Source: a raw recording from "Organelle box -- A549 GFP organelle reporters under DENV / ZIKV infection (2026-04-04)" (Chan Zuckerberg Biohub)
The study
Live human lung adenocarcinoma A549 cells, each well carrying one GFP-tagged organelle marker, were imaged in 3D every 6 h on a spinning-disk confocal. For this marker there is one well each: uninfected (C4), Dengue virus (C5) and Zika virus (C6), 9 fields per well.

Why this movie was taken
It is one field of the Zika virus well (C6), in a collection comparing organelle markers across conditions; it was not chosen for what it shows and may be uneventful. Left panel: GFP-tagged RPL36, a ribosome marker, as a maximum projection that may not span the whole cell depth, reduced in size, gamma 0.7, fixed contrast; the brightest parts can saturate. Right panel: label-free phase of the same field, one plane. 0.352 µm per pixel. Five frames, at 0, 6, 12, 18 and 24 h after the first; filming began a few hours after virus was added, dose not given. No channel reports which cells are infected. Cells can move, divide or detach unseen between frames. Bleaching, drift and focus are uncorrected. Fields of one well may overlap and are not independent replicates.

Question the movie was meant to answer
Do the distribution or brightness of the RPL36 signal, or the shape and number of the cells, change over 24 h in the Zika virus well, and would any change differ from the uninfected and Dengue virus wells?

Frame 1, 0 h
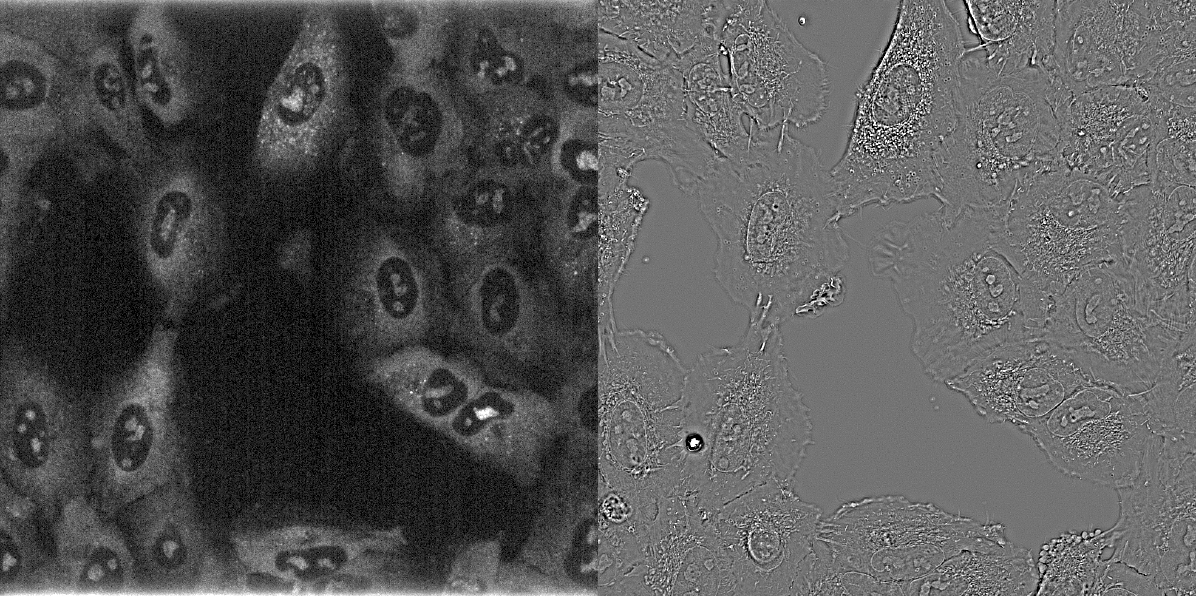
These A549 cells are running a normal-looking ribosome assembly line, which tagged RPL36 lets us follow. RPL36 belongs to the large (60S) ribosomal subunit: known biology has it made in the cytoplasm, imported into the nucleus, built onto rRNA in nucleoli, then exported within new subunits. Both ends of that route show here, as a hazy cytoplasmic pool and bright, often lobed nucleoli, while the nucleoplasm between them stays dark, so little RPL36 resides there. The label cannot separate free protein from subunits or working ribosomes.

Zika virus brings a positive-strand RNA genome but no ribosomes; in other work, host ribosomes on the ER translate it into a polyprotein, and replication compartments form in remodelled ER, often near the nucleus. The experiment asks whether this demand, or the cell's stress response, alters RPL36 distribution, nucleoli or survival.

For now the cells are flat and adherent, with thin, ruffled margins spreading into cell-free gaps and no widespread rounding. RPL36 brightness differs between cells, and a tapered, granular cell and an adjoining pair are brighter, probably through differences in expression or cell thickness. A few cells carry small cytoplasmic puncta of unknown identity. Virus has already been present for hours, so this is not an uninfected baseline, and nothing here identifies infected cells.

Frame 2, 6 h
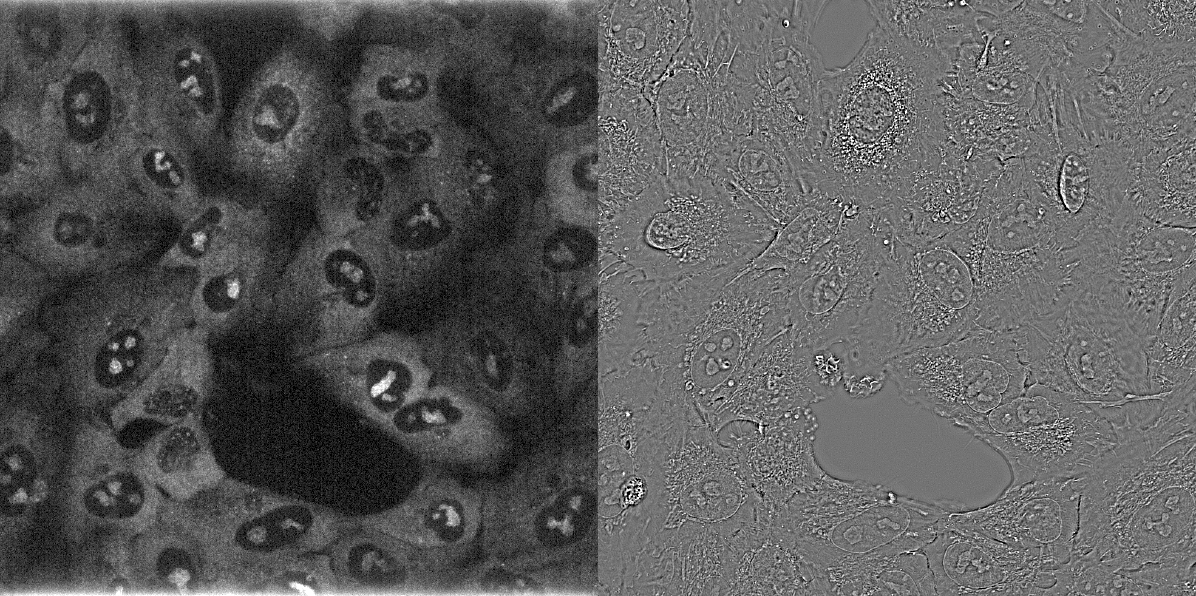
The A549 cells have largely closed the gaps between them while ribosome production continues. Cells now occupy most of the formerly bare area, leaving one main opening, so spreading and migration evidently continue in the virus well; division probably adds cells. The opening's margin has become smooth and concave where edges were ruffled, perhaps because a contractile actin cable now pulls along it, as in other epithelial gaps.

Beside this opening, two adjacent cells hold RPL36 in many small nuclear specks instead of a few large nucleoli. They are probably daughters of a recent division. Nucleoli are known to disassemble in mitosis and rebuild from many small bodies in early G1; nucleolar stress is a less likely alternative, since most neighbours keep compact, bright nucleoli.

The tapered granular cell has probably become the broader cell nearby, its granules now ringing the nucleus and its RPL36 haze dimmer, consistent with flattening. No widespread rounding or shared RPL36 redistribution points to a viral effect.

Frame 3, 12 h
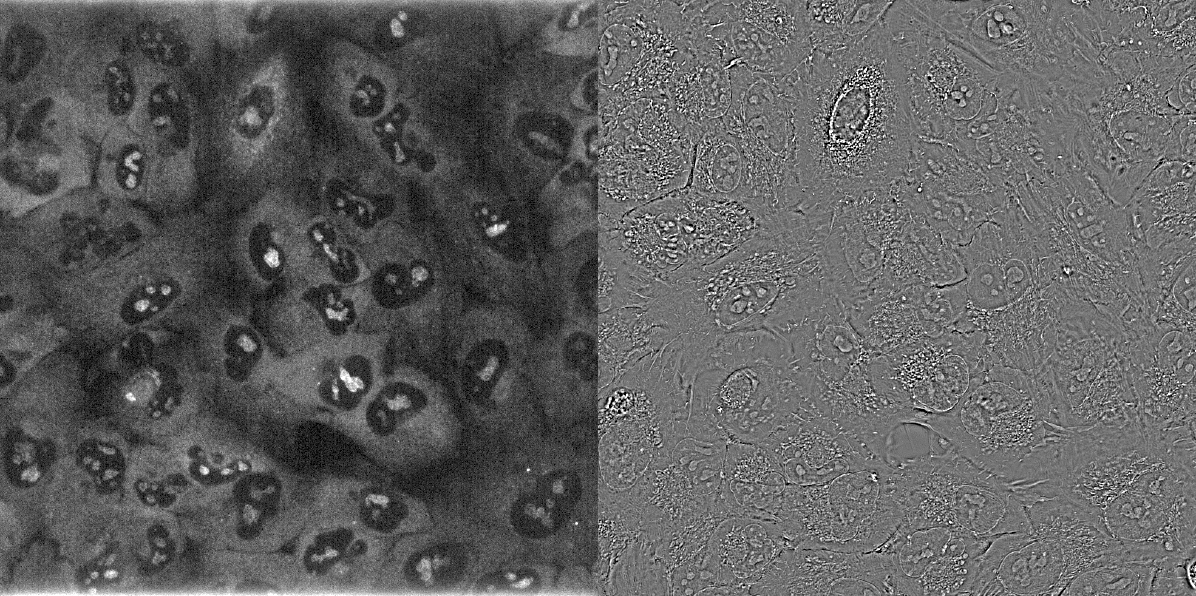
The A549 sheet has almost sealed its last opening: neighbours advanced from several sides, and only a small pocket remains, its rim still smooth. The bright pair moved into the space with compact nucleoli intact, so migration and ribosome assembly continue together.

The two speckled nuclei at the old margin may now be the neighbouring lobed nuclei holding a few discrete nucleoli. If so, nucleoli have coalesced, as early G1 predicts; but the six-hour gap leaves other candidates among these crowded cells, so the support is weak.

More nuclei now look indented or split into lobes. One appears as several pieces around an RPL36-bright centre, with a sharply bounded granular body in phase there, perhaps an engulfed cell or fragment. In other work Zika replication vesicles cluster on one side of the nucleus in A549 cells [PMC13288479], so a compartment is possible. Yet uninfected A549 fields also contain lobed, bent and fragmented nuclei, especially where crowded. Packing, cytoskeletal pressure or faulty division can therefore explain the shapes, and lobing does not identify infected cells.

The granular cell has narrowed again, so its earlier flattening was not lasting.

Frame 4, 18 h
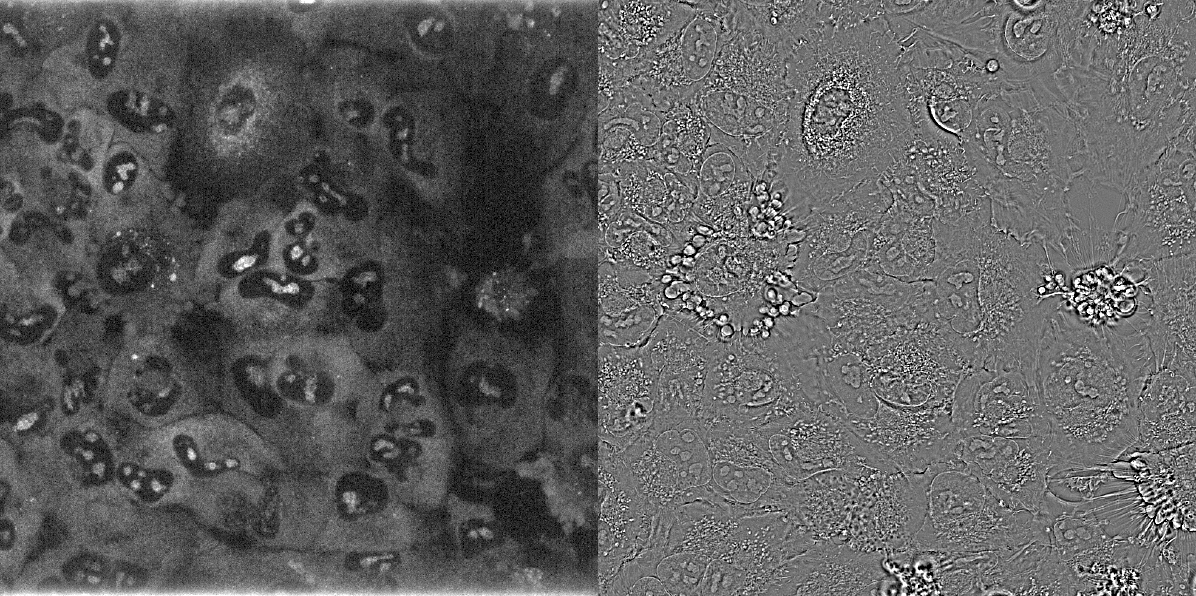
Several A549 cells are now probably dying, the first clear break from normal growth. In phase, about half a dozen sites have broken up into clusters of round blebs; two still hang on retraction fibres, showing that once-spread cells pulled in while anchored. In the cluster with the clearest signal, RPL36 is hazy and speckled, with no dark nucleus or distinct nucleoli, so the nuclear-cytoplasmic partition is probably lost. Dividing A549 cells also retract on fibres, can bleb and lose the dark nucleus, so a smoother retracted cell could be in mitosis; fragmentation and speckling favour death. Blebs also ring a flat cell with dim but intact nucleoli; it may be blebbing itself or lie beneath a neighbour's fragments.

The old pocket has probably closed. Retracting cells leave small clear patches crossed by fibres, but thin lamellae still cover nearly all the ground, so the sheet has not reopened widely.

The blebbing suggests apoptosis, which Zika can trigger in A549 cells, though reported days after infection and mainly where RIG-I is missing [PMC7349056]. Two uninfected fields lack such clusters of broken cells, which makes crowding or imaging alone less likely; dengue fields contain refractile bodies too.

Most survivors keep distinct nucleoli, arguing against wholesale ribosome-assembly collapse. Many nuclei remain bent or lobed, as in crowded uninfected sheets. The granular cell has spread again, its RPL36 concentrated around the nucleus.

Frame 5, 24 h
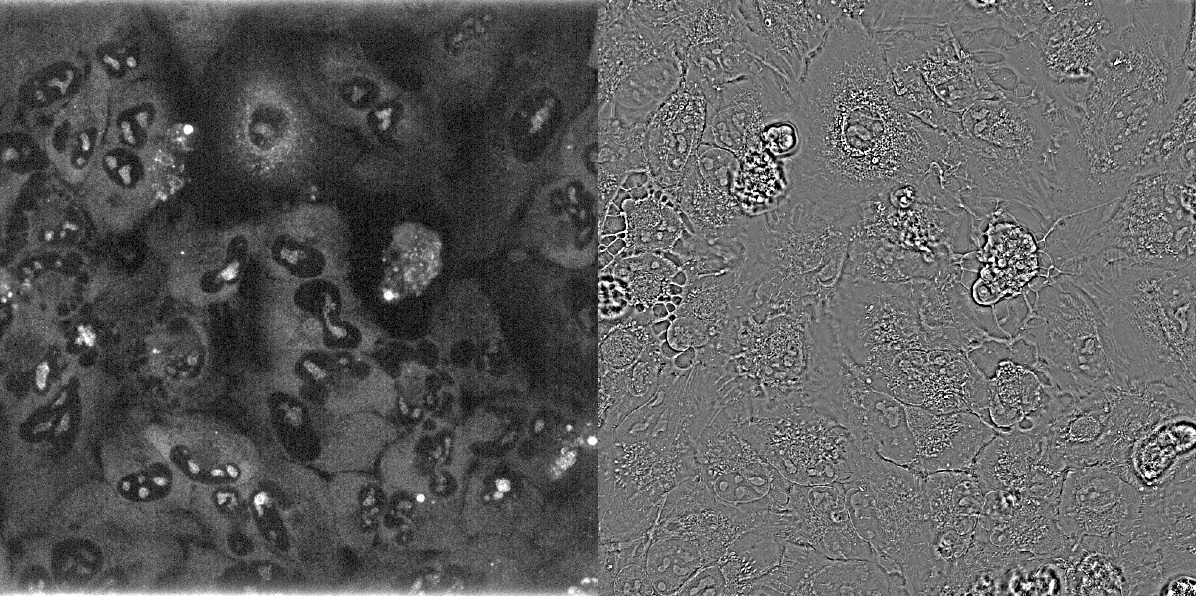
A549 cells continue to die, yet most that remain still keep nucleoli. About seven compact, refractile, granular bodies now lie in the field, several carrying speckled RPL36 and no recognisable nucleus; one keeps branching retraction fibres. Their bright spots probably reflect condensation, not new synthesis. The earlier bleb ring has gone. Flat cells again cover the lower retraction site, while a dark RPL36-poor moat surrounds one dying body, so spreading continues alongside death.

Nuclei still bend or pinch around smooth, RPL36-containing cytoplasm; one is dumbbell-shaped, with its nucleolus drawn through the neck. ER-rich replication compartments could press on nuclei this way, but uninfected nuclei become similarly lobed when the sheet closes. Crowding or faulty division is therefore an equally good explanation.

At one edge of the field, cells have acquired a foamy mesh of rounded compartments several micrometres wide in phase, with matching voids in RPL36. These may be cytoplasmic vacuoles; Zika is reported to induce ER-derived ones before a non-apoptotic death in other cells [PMC6971992]. Gaps between retracting processes could look similar. The same mesh appears in dengue fields, so it is not unique to Zika.

The granular cell persists, with perinuclear RPL36 and a dimmer nucleolus.

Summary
Tagged RPL36 marks both ends of ribosome production: nucleoli, where large subunits assemble, and the cytoplasm, where ribosomes work. Known biology links them by nuclear import and subunit export, steps this label cannot resolve. At 0 h, spread A549 cells showed bright nucleoli, dark nucleoplasm and hazy cytoplasm. They closed most gaps by 6 h and nearly the last by 12 h, with cell-free area falling from about 7,800 to 1,900 to 40 µm², probably by migration, spreading and division. Two adjacent cells with speckled nuclei at 6 h were probably in early G1; their later identity is uncertain.

Indented and lobed nuclei, a few present early, became more prominent from 12 h as the sheet filled. At 18 h about half a dozen sites held blebbing, broken-up cells, though almost no bare ground reopened. By 24 h about seven compact, probably dying bodies were present, and foamy, perhaps vacuolated cells appeared at one edge. Most survivors kept nucleoli throughout, so ribosome assembly sites outlasted the visible damage around them.

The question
Partly answered. RPL36 distribution changed mainly locally: it was excluded from foamy spaces (24 h) and lost its normal partition in dying cells (18 and 24 h). Field brightness rose as cells filled the view, then fell about 10% from 12 to 24 h; a second Zika field behaved alike. Two uninfected fields kept brightening, but they were still filling, and bleaching and focus are uncorrected, so this is not a proven loss of ribosomes. By eye, visible nuclei rose from about 25 to 33 to 44 over 12 h, then levelled or fell slightly.

The clearest difference is death: probable dying bodies appeared in both Zika fields from 18 h and in two dengue fields (from 6 to 12 h in one, 18 h in the other), but not in two uninfected fields. This fits infection without being specific to Zika. Uninfected fields began sparser and closed later, infected cells are unmarked, and there is one well per condition, so well or density effects remain possible. Lobed nuclei occurred in every condition.

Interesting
1. Nuclei bend around smooth domains that retain RPL36 (12 to 24 h), but uninfected nuclei do so too when the sheet closes. The deformation is clear; a Zika cause is unsupported here. Vimentin gathers in nuclear hollows of uninfected cancer cells [PMC11647624], a plausible alternative. Stain for viral double-stranded RNA, ER and vimentin, and compare nuclei at matched cell density.

2. Cells at one edge contain rounded RPL36-poor spaces at 24 h, and dengue fields show the same mesh. These could be ER-derived vacuoles, a route to non-apoptotic death alongside the blebbing seen at 18 h, or gaps between retracting processes. Confidence in vacuoles is moderate to low. Image ER, lysosome and membrane markers with a caspase reporter, at shorter intervals.

3. The persistent granular cell's nucleolus dimmed unevenly, from about 2.6 times its perinuclear RPL36 at 0 h to 1.8, 2.0, 1.6 and 1.4 at later frames. This could reflect reduced ribosome synthesis, stress or senescence, but the change may be focus in a thick cell. Confidence is low. Full-depth stacks, nascent-rRNA labelling, senescence staining and viral antigen would separate these.

